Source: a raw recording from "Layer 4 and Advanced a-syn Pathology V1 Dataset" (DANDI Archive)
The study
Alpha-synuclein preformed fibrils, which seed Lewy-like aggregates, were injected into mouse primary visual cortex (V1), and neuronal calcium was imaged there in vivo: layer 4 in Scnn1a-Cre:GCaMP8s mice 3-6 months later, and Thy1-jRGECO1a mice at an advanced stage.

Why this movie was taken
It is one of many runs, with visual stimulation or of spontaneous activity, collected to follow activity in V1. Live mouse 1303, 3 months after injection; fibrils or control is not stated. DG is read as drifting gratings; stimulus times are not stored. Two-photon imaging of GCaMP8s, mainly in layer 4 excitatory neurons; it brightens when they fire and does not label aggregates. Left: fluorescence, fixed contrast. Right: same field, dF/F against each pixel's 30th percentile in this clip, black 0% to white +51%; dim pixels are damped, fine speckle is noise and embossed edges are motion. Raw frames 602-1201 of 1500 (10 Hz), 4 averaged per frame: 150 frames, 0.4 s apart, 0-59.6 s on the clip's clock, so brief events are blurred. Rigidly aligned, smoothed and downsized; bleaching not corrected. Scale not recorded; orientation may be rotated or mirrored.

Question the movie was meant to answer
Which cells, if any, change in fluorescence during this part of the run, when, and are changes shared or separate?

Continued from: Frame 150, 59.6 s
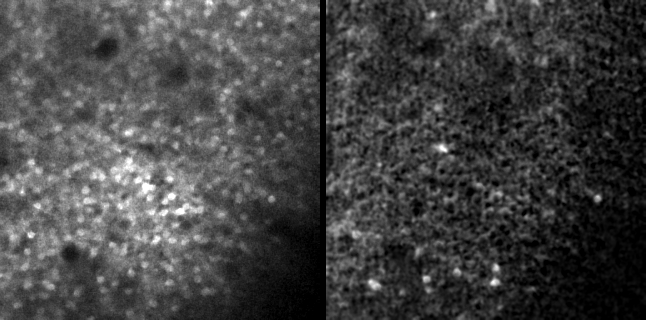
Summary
Excitatory neurons, mainly of layer 4, receive thalamic and local cortical input. When they spike, calcium enters and brightens GCaMP8s, then is cleared. Through this minute the patch fired sparsely: small, changing sets of neurons lit up while most stayed near baseline. About half a dozen cells were active at 0 s, and different ones relayed activity from 5.6 to 12.8 s, including one neuron elevated for about 6 s. Near-silence at 10.0, 16.8, 22.0, 30.0-31.2, 34.4, 41.2-42.0, 46.8, 53.2 and 57.6 s alternated with swells, for example near 8, 12, 19, 24, 27.6, 32, 40, 42.8, 51.6 and 59.2 s, some starting on one side of the patch. Haze and active-cell number tended to rise every 4.0 s, with six or seven cells active near the crest and about two in the trough. Within swells, neurons joined and left at their own times, and some rose as the haze sank, as at 32.4-32.8 s. Most lulls came with no loss of sharpness, so they probably reflect waning shared input; movement contributed to some rises. The rhythm suggests gratings drove part of the activity. Any effect of fibrils remains unknown.

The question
The movie answers this partly. Dozens of compact somata changed, both separately and together. Separate firing is clearest where a neuron stayed bright or rose against falling haze: the long-active cell at 10.0 s, the cell near the field edge and two others at 32.4-32.8 s, and the cells that outlast the haze at 40.8 s. Shared recruitment is suggested at 0 s, 26.4 s, 32.0 s, 44.0 s, 47.6-48.0 s (a neighbouring pair) and 59.6 s. The haze swings, from about -10% to +17%, are largely real at their floors, where cells stay sharp and still; tissue movement or blur accompanies 0.4-2.4, 12.0-14.8, 42.4-43.2, 45.6-46.8, 51.2 and 59.2 s. Single responses still cannot be assigned to a stimulus without its times.

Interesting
1. Activity carries a 4.0 s rhythm, in the same phase in each third of the clip, in both haze and somata. The same period appears in somata in two other grating runs, one from this mouse, but not in a fourth grating run or in two spontaneous runs. A 4 s grating cycle would explain it. Confidence is moderate for the rhythm, lower for the cause. Recover the stimulus log and average each cell by grating direction. A calcium-independent reference fluorophore, running and pupil size would separate arousal and brightness changes.

2. Bout length differs widely: a few neurons stay elevated for 6-7 s, while most bouts last under 1 s. This could reflect sustained input, tuning or altered excitability. Confidence is good for the difference, low for its cause. Deconvolve full-rate traces, align them to stimuli, and compare fibril and control mice.

3. Some cells recur together: several below the bright patch and one at the dim margin are active at 0, 2.4-2.8 and 59.6 s, and two toward the field edge at 32.0 and 51.2 s. Confidence is good that the positions match, low for an ensemble, because the whole active sets at 0 and 59.6 s are no more alike than many unrelated moments. Test co-activity across all 1500 frames against time-shuffled traces.

